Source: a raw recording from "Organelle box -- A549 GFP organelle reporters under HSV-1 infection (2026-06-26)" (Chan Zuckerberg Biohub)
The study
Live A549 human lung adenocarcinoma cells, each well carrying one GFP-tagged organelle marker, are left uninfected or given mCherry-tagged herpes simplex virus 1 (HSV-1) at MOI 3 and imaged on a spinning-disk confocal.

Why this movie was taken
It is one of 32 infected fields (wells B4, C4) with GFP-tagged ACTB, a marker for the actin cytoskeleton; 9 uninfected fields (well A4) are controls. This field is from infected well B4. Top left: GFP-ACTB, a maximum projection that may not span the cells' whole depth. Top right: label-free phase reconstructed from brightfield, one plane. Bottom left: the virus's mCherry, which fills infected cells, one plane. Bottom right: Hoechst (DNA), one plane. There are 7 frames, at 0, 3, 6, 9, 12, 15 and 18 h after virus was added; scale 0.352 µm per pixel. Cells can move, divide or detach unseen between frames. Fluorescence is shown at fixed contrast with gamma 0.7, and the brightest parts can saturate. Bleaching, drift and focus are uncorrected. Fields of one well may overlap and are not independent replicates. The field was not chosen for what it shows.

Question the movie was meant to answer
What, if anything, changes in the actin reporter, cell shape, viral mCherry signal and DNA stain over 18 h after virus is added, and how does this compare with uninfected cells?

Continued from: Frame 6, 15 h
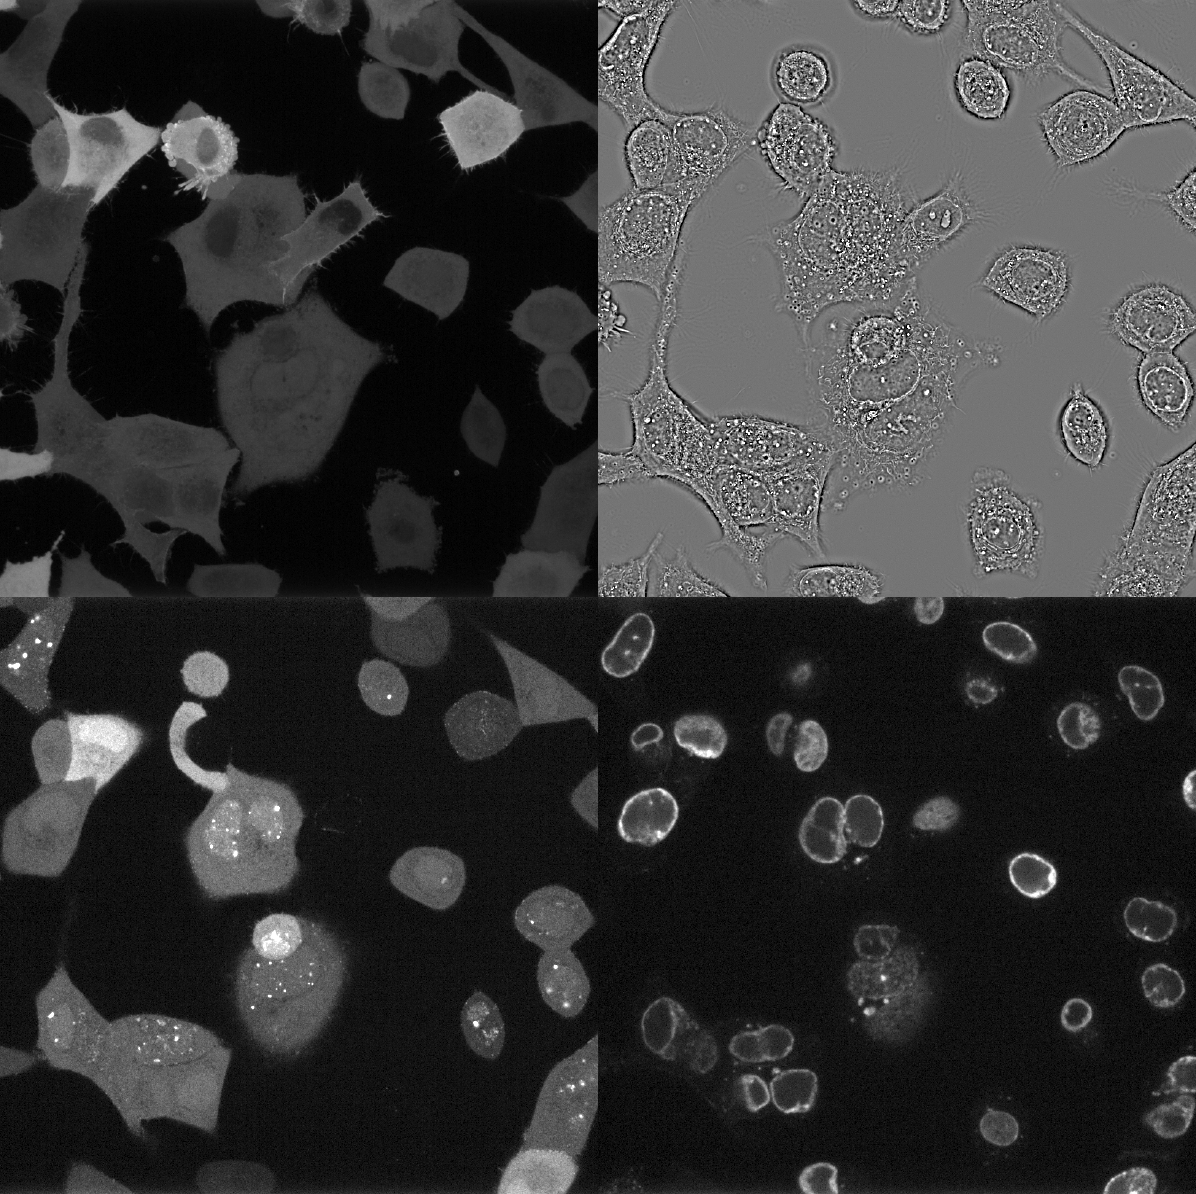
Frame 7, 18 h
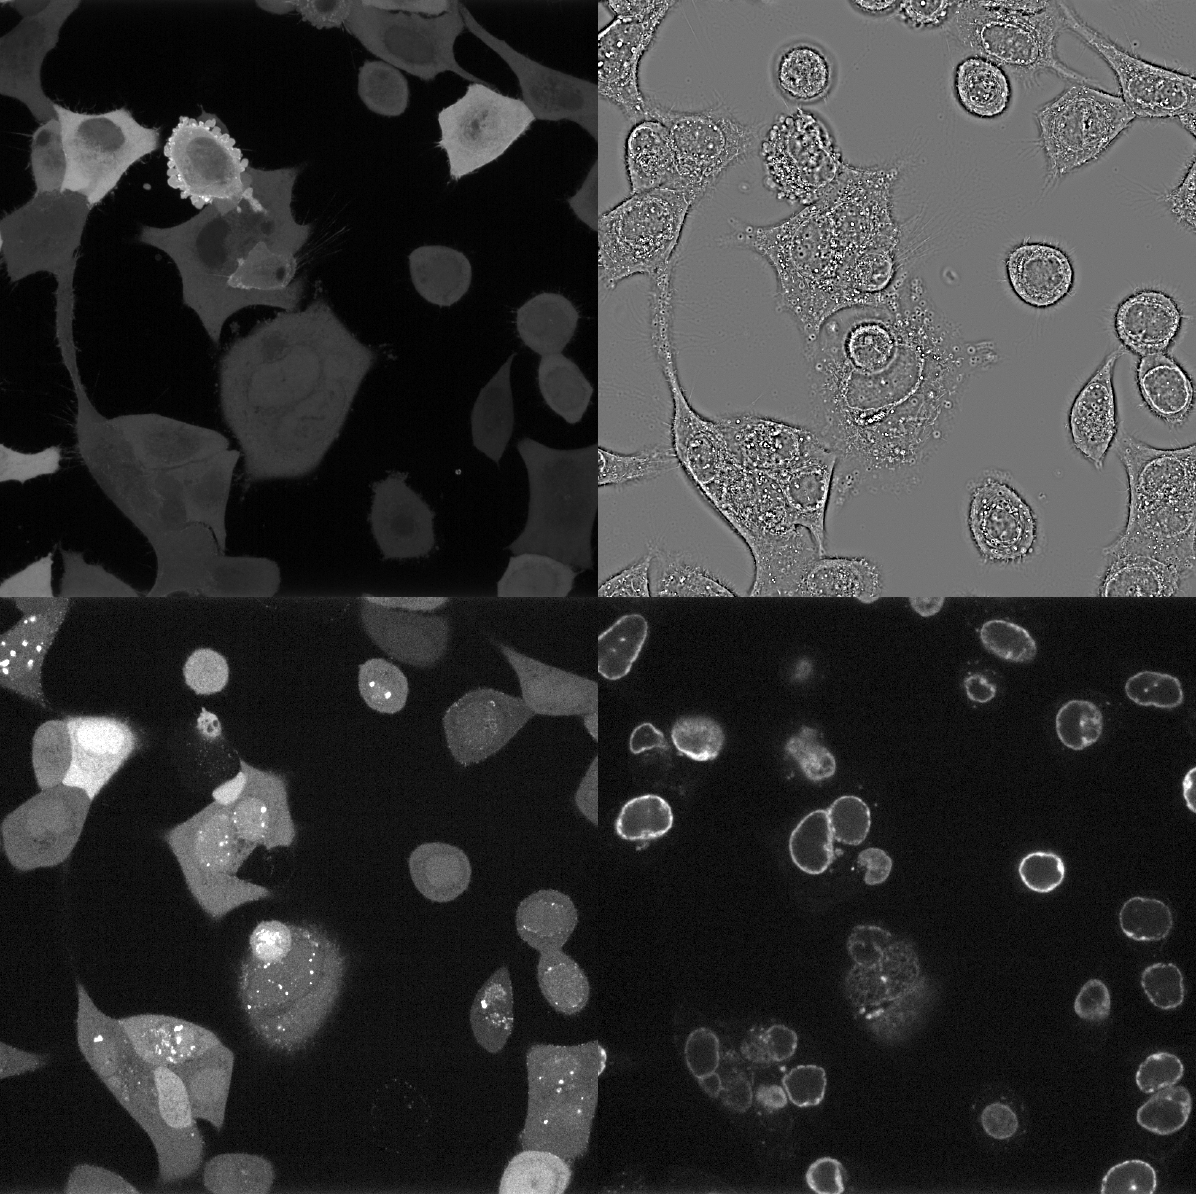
Infected cells keep accumulating viral protein, but the cluster at lower left again shows sharp mCherry steps: the oval cell and a small neighbour are brighter than the cells beside them, the small one about twofold. Freely mixing cytoplasms should not separate like this, which weighs against a syncytium there.

The crescent cell from the original pair is reduced, in this plane, to a vacuolated fragment and an mCherry-positive wedge on either side of the knobbly cell. It has probably broken up, though a bridge above or below the plane would be missed. The knobbly cell, still without diffuse mCherry, now blebs around its whole edge over irregular chromatin; strong cortical contractility or early death could explain this. The elongated mCherry-negative cell contracts into a notch in the two-nucleus cell, leaving long retraction fibres, and its nucleus becomes compact and indented. Marked contraction therefore still occurs without detectable infection.

Faint mCherry puncta now dot cells without diffuse mCherry, including an isolated spread cell where they lie mostly near the edge and chromatin stays even: perhaps virus particles from neighbours.

Puncta enlarge in the oval and spindle cells, and some in the large central cell lie near its nuclear borders, possibly late assembly or egress. The isolated angular cell rounds again, while other infected cells stay spread: actin reorganises cell by cell, without uniform collapse.

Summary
GFP-ACTB reports actin distribution while HSV-1 expresses its genes, and it shows A549 cells retracting as a sheet but remodelling individually. At 0 h most cells were spread, but the future earliest expressers were already compact. That pair gained mCherry by 3 h; the upper cell has little detectable GFP-ACTB, so its actin cannot be read. Between 3 and 6 h many cells rounded, leaving retraction fibres, and covered area fell from about 70% to 45% of the field, while only about a quarter of nuclei lay in mCherry-positive cells. By 9 h about two thirds did, often with nuclear puncta. Several rounded cells then respread, but coverage stayed near 40%.

From 9 to 18 h, mCherry deepened and most infected nuclei acquired rimmed, cleared chromatin, consistent with expanding replication compartments [PMC6832731]. Two probable fusions stand out: a compact cell merges into the large central cell by 6 h, and two cells separate at 6 h share an outline from 9 h and fairly even cytoplasmic mCherry by 12 h. At lower left, mCherry levels converge at 15 h but separate again at 18 h, so a larger syncytium is unlikely. By 18 h one original cell had probably fragmented and its mCherry-negative, actin-rich neighbour blebbed, but many infected cells remained intact.

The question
All four readouts change, and three uninfected fields help separate infection from culture. mCherry rises from 3 to 18 h and never appears diffusely in uninfected cells. Hoechst becomes rim-weighted: the median rim-to-centre ratio goes from 0.4 to about 1.7 here and stays below 0.5 in uninfected nuclei. Cell shape diverges early: uninfected interphase cells stay flat, fill the field (about 45% to 87% covered), divide and gain nuclei, whereas this field and two other infected fields retract by 6 h and do not recover; no mitotic figure was seen here. In the actin reporter, GFP-ACTB becomes less excluded from the nuclear area (median nuclear-to-cytoplasmic ratio about 0.5 to 0.75; roughly steady at 0.5–0.6 in uninfected cells), although rounding contributes in a projection. Extended and compact infected cells coexist at 18 h, and marked contraction also occurs without visible mCherry, so infection below detection or signals from neighbours cannot be excluded. Diffuse GFP-ACTB cannot show whether filament content changed, and bleaching, shape and focus limit intensity comparisons. The uninfected fields come from one well, so well effects remain possible, and frequencies are not established.

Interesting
1. Rounding is reversible in single cells. The multinucleate cell is round at 6 h, spread at 9 h and drawn out by 15 h; an isolated cell goes from about 610 to 300 to 620 µm² between 3, 6 and 12 h. Uninfected interphase cells show no such wave, so virus or inoculum is the likelier trigger; the mechanism is unknown. Compare mock and UV-inactivated virus, imaging every few minutes with myosin inhibition.

2. One infected cell may lie inside another. The small central cell, beside its large neighbour early on, is a round, shrinking body within its outline at 15–18 h, with distinct mCherry. It indents the neighbour's nucleus, and GFP-ACTB is dimmer at its centre even in projection, which simple overlap explains less well. This could be entosis-like internalisation or deep invagination; confidence is low to moderate. Test with 3D membrane imaging and ROCK inhibition.

3. Nuclear exclusion of GFP-ACTB weakens. In the large central cell, which stays spread, the smaller nucleus goes from about 0.5 of cytoplasmic signal at 6 h to about 1.1 at 18 h. The two-nucleus cell keeps at least one dark nucleus, so this is not universal. Actin may enter the nucleus, or cytoplasm above it may contribute to the projection. The change is clear, the cause is not. Measure nuclear-to-cytoplasmic ratios in confocal sections with a nuclear-envelope marker.

